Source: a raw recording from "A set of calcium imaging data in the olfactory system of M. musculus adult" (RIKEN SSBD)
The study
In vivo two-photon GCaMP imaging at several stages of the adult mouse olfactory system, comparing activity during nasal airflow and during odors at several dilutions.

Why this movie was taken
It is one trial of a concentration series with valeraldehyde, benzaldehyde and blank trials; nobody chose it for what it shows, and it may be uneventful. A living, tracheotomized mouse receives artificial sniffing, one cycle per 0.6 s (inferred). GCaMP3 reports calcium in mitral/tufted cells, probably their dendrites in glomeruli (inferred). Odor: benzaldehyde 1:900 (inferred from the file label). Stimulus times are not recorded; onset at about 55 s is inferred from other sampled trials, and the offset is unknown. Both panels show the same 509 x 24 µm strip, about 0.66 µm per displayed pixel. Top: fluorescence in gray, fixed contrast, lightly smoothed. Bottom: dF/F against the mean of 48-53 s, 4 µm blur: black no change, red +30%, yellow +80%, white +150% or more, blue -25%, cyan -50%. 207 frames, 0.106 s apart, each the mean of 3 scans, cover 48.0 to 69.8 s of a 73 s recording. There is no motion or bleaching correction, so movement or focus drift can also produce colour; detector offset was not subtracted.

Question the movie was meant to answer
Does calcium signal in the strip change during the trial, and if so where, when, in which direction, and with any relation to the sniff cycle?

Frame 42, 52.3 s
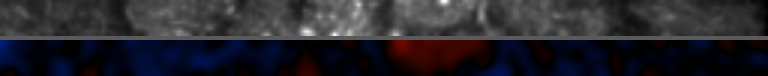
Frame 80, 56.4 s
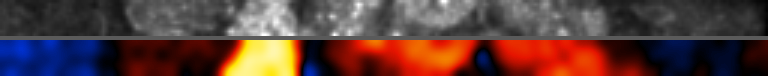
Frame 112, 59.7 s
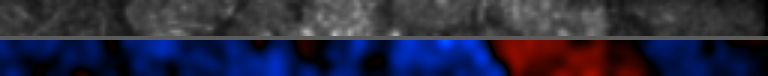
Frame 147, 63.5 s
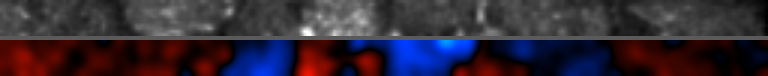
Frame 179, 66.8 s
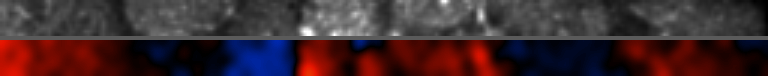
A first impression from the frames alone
Bright border structures dim together through most of the probable odor period and return near 61-62 s, two ending above baseline. Seen: all three are distinct before odor, become faint or hard to find in most frames between about 56 and 60.4 s, and are distinct again by about 61.7 s. The last two then exceed reference until the end. Their time course resembles the suppressed left end more than the glomeruli they border. The notes treat the border patches separately, as local suppression or slight focus offset; the shared timing is not explained. Inference: they could be juxtaglomerular or external tufted somata, or passing dendrites of other glomeruli, that are suppressed by odor and rebound. The main rival is a small depth excursion during odor delivery that reverses at valve closure. If so, part of the lows from 56 to 61 s would be optical, which makes this important either way.

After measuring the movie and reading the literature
Three border structures dim, but not in step
Three small bright structures beside odor-processing units in one mouse's olfactory bulb all dimmed after an odor probably arrived, but they recovered at different times, and two of them carried the sniff rhythm of the unit they touch, so a single focus shift or shared signal is an unlikely explanation.

What could not be tested comes first: there is no z-stack, second channel, stimulus trace or source paper, so focus is judged only indirectly and cell identity is untested.

Three small bright structures at glomerular borders looked, in stills, as if they dimmed and returned together. All three do dim and recover, and two of three (B and C) end 45-50% above baseline. They are not in step. In raw traces all three are low together in 18 of 70 frames, 57.3-59.1 s. Recovery is staggered: B is at baseline by 60 s and jumps near 61 s, the left spot A returns at about 61.5 s, and C reaches baseline at 62-63 s and climbs further. Removing local background keeps this order.

One check went against my first reading. Subtracting the gap to the right of A makes A fall at 55 s like the others, so that joint dimming covers 41 of 68 frames. The gap, however, takes up light from the strongly excited glomerulus beside it. A two-sided fit puts A's fall near 57 s, and shows that its raw rise at onset is mostly background. A's onset is therefore model-dependent; the recoveries are not.

The sniff rhythm gives separate evidence. In 5 of 5 movies A's best partner is the glomerulus to its left and B's is the one it adjoins (0.75-0.88). In the blank, A's pairing is almost tied with a distant glomerulus, and after gap subtraction it holds in 4 of 5. C has no consistent partner and shares its course with a patch at its foot.

The reader's resemblance to the suppressed left end holds for the slow course of B and C in this trial, and B and C do fall together; a partly shared input to them remains possible. It reverses for B in benzaldehyde 1:100, where A and C brighten and B dims. Joint dimming recurs in valeraldehyde 1:300, and in none of the other three movies.

A depth shift as main cause is unlikely: B is back while A and C are low, a sharp dendrite keeps its contrast, and lateral shift is largest late. Texture dips slightly on the left, so a small optical part is not excluded. In the blank B brightens slightly.

The best reading is ordinary, separate calcium signals with overlapping suppressions, probably of mitral/tufted origin (inferred). Suppressed and offset responses beside glomeruli are in print (PMC3578271), as are opposite responses among sister cells. What remains is mainly a caution: these lows are probably not mainly optical.

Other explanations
1) Partly shared suppression of B, C and the left end by a common input, about 15%. For: simultaneous onset, slow r B-C 0.76 and B-G0 0.97 here, B-C 0.84 in Val 1:300. Against: slow B-C is -0.31 and B-G0 -0.43 in Bz 1:100; C recovers about 2 s after B.
2) Reversible depth excursion as the main cause, about 7%. The decisive tests (z-stack match, calcium-independent channel) cannot be run here. Indirect evidence against: B is at baseline at 59.8-60.9 s while A and C are low, raw or background-subtracted; the sharp dendrite at x 102 keeps its contrast (13,13,15,14,15,14); lateral shift is at most about 0.6 px (0.4 um) and largest at 60.7-62 s and after, not in the early dim period; fast registration jitter barely correlates with the three traces (|r| up to 0.28). Texture r to baseline stays 0.86-0.97 in four bordering regions during the dim period. Against me: it dips to 0.86-0.88 on the left, which is no higher than some between-trial values, so a small focus contribution is not excluded. The between-trial falls (0.72-0.86 for the blank) include realignment and activity differences, so they are only a rough positive control.
3) Valve or airflow artefact, about 3%. In the one blank, 0 frames of joint dimming; B brightens 14-24% and A and C change -3 to +7%. A blank event exists, with the wrong sign.
4) Bleaching: excluded by recovery and overshoot.
5) Light from excited G2 obscuring A: real; it blurs A's onset at 55-57 s, not its later lows.

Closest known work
Nearest opened: PMC3578271 (passages read). Juxtaglomerular neurons with ON, OFF and INHIBITED odor responses clustered near their parent glomerulus, plus inhibited glomerular neuropil. Same: small structures at glomerular borders suppressed by odor and recovering at its end. Differs: synthetic dyes, mixed cell types; sniff-rate pairing with a glomerulus was not seen in the passages read. Left as new: nothing of general weight, only these three structures' traces.
PMC6597857 (passages read): artificial inhalation; suppression in some mitral/tufted cells, diverse timing within one glomerulus. Differs: averages over single inhalations.
PMC5890244 (passages read): sister mitral/tufted cells excited or inhibited by the same odor, sign changing with concentration. Differs: spikes, awake.
PMC8059884 (passages read): suppressive calcium signals in mitral/tufted glomeruli, usually with reduced glutamate signal.
PMC11908152 (passages read): suppression in subsets of glomeruli grows with excitation.
PMC3610170 (passages read): mitral/tufted odor imaging in GCaMP2 mice, less close.
PMC3761593 (Patterson 2013, odor afterimage in title): not openly readable, a lead only.

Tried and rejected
Depth shift as the main cause (texture, dendrite contrast, registration). Shared dimming in the blank (0 frames). Matching C to a sampled glomerulus at sniff rate (no consistent partner). One-sided gap subtraction for A's onset: rejected because the gap takes up G2 light, though it supports the reader's joint onset. My first statement that A clearly rises with its glomerulus at odor onset is withdrawn as mostly background.
Display processing: each frame averages 3 scans (0.106 s) and is smoothed. Averaging cannot make or remove recovery differences of 1-2 s, but smoothing mixes a spot with its surround. The 56-61 s stills were a sparse excerpt, about one per sniff, which made overlapping dimming look synchronous. dF/F colour was not used.

